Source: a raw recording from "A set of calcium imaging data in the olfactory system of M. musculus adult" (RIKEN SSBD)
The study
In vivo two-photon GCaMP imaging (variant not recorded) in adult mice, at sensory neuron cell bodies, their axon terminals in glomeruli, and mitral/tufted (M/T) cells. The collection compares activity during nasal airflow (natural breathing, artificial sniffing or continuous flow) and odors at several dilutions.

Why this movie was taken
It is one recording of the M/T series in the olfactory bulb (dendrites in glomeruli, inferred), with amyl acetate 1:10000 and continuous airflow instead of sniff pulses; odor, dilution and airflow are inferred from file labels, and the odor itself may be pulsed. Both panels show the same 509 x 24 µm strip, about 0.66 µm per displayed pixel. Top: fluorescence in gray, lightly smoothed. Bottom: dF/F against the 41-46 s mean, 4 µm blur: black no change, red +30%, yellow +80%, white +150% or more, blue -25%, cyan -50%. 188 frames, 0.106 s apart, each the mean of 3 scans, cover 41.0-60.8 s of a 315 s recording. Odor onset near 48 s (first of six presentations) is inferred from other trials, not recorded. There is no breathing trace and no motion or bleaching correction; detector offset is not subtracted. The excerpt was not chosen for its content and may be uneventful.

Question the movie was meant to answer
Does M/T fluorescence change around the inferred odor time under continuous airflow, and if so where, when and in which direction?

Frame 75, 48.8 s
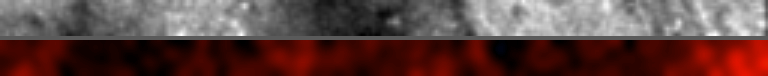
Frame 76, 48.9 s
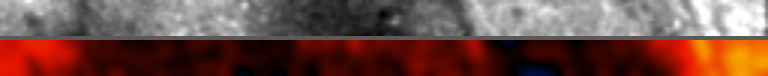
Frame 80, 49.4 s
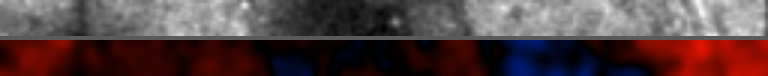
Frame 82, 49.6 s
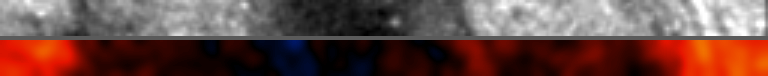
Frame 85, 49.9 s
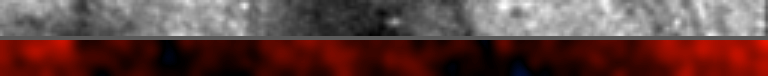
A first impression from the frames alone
Two widely separated patches fire the same pair of bursts despite nominally continuous airflow. Seen: both patches rise together at 48.8-48.9 s, peak at 49.0 s (about 70% and 33%), fall, peak again at 49.6-49.7 s (about 45% and 32%) and are nearly at rest by 50.0 s. Borders hold their places and the large bright territory between them does not burst. At rest the two patches run largely independently. Inference: they probably share one pulsed drive, such as residual breathing, pulsed odor delivery or a shared circuit rhythm. A pulsed response is unexpected if steady flow removes sniff packaging, and the burst train stops after two. The inferred odor time makes odor causation unproven.

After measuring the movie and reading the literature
Two distant olfactory bulb patches flash twice together
In one event near the presumed odor time, two separate patches of a mouse's olfactory bulb brightened together twice within about a second although airflow was labeled steady; an odor input arriving in two pulses is the likeliest cause, but without odor-valve or breathing records the cause is untested.

The cause could not be tested: there is no valve, flow or breathing trace, no control movie, and one event in one 20 s excerpt.

What is seen is solid. Two patches at opposite ends of the strip brighten twice together (2 of 2 named patches, 1 of 1 event). The right goes 65.5%, 21%, 43%; the left 32%, 11%, 31%. Half-rises differ by 0.00 s (-0.035 to 0.05), and the intervals are 0.55 s and 0.59 s. The patches are uncorrelated in quiet frames (0.025) and correlated in the event (0.925); the joint z reaches 10.2 and 6.8 against at most 1.24 in 168 other frames. The large bright territory stays within 1.9 SD.

Several measurements complicate this. The middle patch (x 410-460) makes a smaller onset transient but has no 49.6 s peak. Four central blocks have a weak second rise at 49.9 s instead. The right patch has spontaneous transients of up to 15-19%, and its dip between bursts is only about 3 SD. Its gray pixels clip at the first peak (38% at f77), which my first version missed; the dF/F colours do not clip. Lateral motion is under 0.3 px. Averaging three scans, blurring by 4 um and a fixed baseline cannot make two paired peaks, but the short excerpt can hide whether they recur.

The biology is probably ordinary: two inferred mitral/tufted glomerular territories sensitive to amyl acetate receive one input that arrived in two pulses. I give this 45%, down from 60%. The reduction comes from a missing test, now run. A 1.55-1.95 Hz rhythm is absent from both patches before and after the event, although the test recovers an injected 2% rhythm on the left and 5% on the right. Residual breathing would therefore have to matter only while odor is present; delivery ripple remains possible. An onset-plus-offset response (18%), a circuit rhythm or inhibitory dip (18%) and spontaneous co-activation (16%) stay open. OFF responses are rare in print (2-3%).

The nearest paper opened, PMC3027679, found no slow bulb rhythm in 27 trials of continuous clean airflow in rats. The quiet frames here agree. In anesthetized mice, breath-linked mitral/tufted transients are standard. What is left is one paired burst near a presumed odor time. The probable source, Iwata et al. 2017, was not readable; only the file name suggests that this recording feeds its Figure 7/S7. Averaging the six presentations with valve and breathing times would decide the cause.

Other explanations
(1) Onset plus offset (or rebound) response to one short odor pulse, about 18%. For: exactly two bursts, then silence. Against: OFF responses were 3% of juxtaglomerular responses and 2% of responding glomerular regions in PMC3578271; both patches would need ON and OFF. The pulse length is unknown, so this was not tested. (2) Circuit rhythm or inhibition-made dip started by odor onset, about 18%. For: the central patch does not follow the 49.6 s burst; second/first ratio differs (0.97 in L, 0.65 in R); no rhythm at rest. Against: near-simultaneous in patches uncorrelated at rest; only two cycles. (3) Spontaneous co-activation or arousal, about 16%. For: one event, no stimulus trace, the right patch is spontaneously active. Against: joint z 10.2 and 6.8 against 1.24 elsewhere in 20 s; how often such events occur in the other 295 s is unknown. (4) Motion, focus, light or display artefact, about 3%. Against: lateral shifts within +/-0.3 px as in quiet frames, neighbour at 1.9 SD. Axial motion cannot be excluded from one plane, but it would have to leave borders in place and brighten both ends.

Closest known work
Nearest: PMC3027679 (opened, passages): rat with nasal flow decoupled from breathing; continuous deodorized airflow never gave a slow LFP rhythm in 27 trials in three rats, and mitral cells fired continuously under continuous airflow (its citation of Sobel and Tank 1993). Same: steady flow. Differs: rat electrophysiology, no odor in that test. My quiet frames agree with it (no slow rhythm); what is left as new is one double burst near odor time in two M/T territories. PMC3610170 (opened, passages): GCaMP2 M/T populations in anesthetized mice show individually discernible breath-linked fluorescence changes, and global responses can report sniff timing. Same: shared burst timing in the output population; differs: free breathing. PMC3432043 (opened, passages): its discussion says slow unit patterning was not observed during continuous odor stimulation (citing Sobel and Tank). PMC6597857 (opened, passages): inhalation-linked M/T GCaMP6f responses with deliberate single inhalations. PMC3578271 (opened, passages): ON and OFF responses to odors including isoamyl acetate; supports a rival. PMC7378796 (opened, passages): sniff-locking visible in M/T GCaMP6f, decay about 150 ms. PMC13330860 (opened, passages): theta (2-8 Hz) in the human bulb during one long sniff, peripheral or intrinsic origin open; differs: species, LFP, rate.

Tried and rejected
Lateral movement (within +/-0.3 px). Global brightness change (bright territory within 1.9 SD). Repeated frames (minimum difference between any two frames 8.1 gray levels). Ongoing breathing rhythm at 1.55-1.95 Hz in quiet frames, now with an injected positive control: rejected at 2% amplitude or more in L and 5% in R; smaller rhythms are not excluded. Weak autocorrelation bumps of 0.2-0.25 at 6-8 frames in L and the middle patch remain. Chance double event elsewhere (template match z 15.7 and 8.7). Gray-panel percentages rejected as absolute values: black point subtracted and right-patch pixels clipped at the first peak. Processing: averaging 3 scans per frame (0.106 s) can blur peaks and hide lags under about 0.05 s but cannot make a two-peaked event 0.55 s apart in two places; the 4 um blur (about 6 px) cannot link patches about 600 px apart, although it can soften the right border; the baseline is a constant per pixel and cannot create timing; the 20 s excerpt can hide repetition or similar spontaneous events.

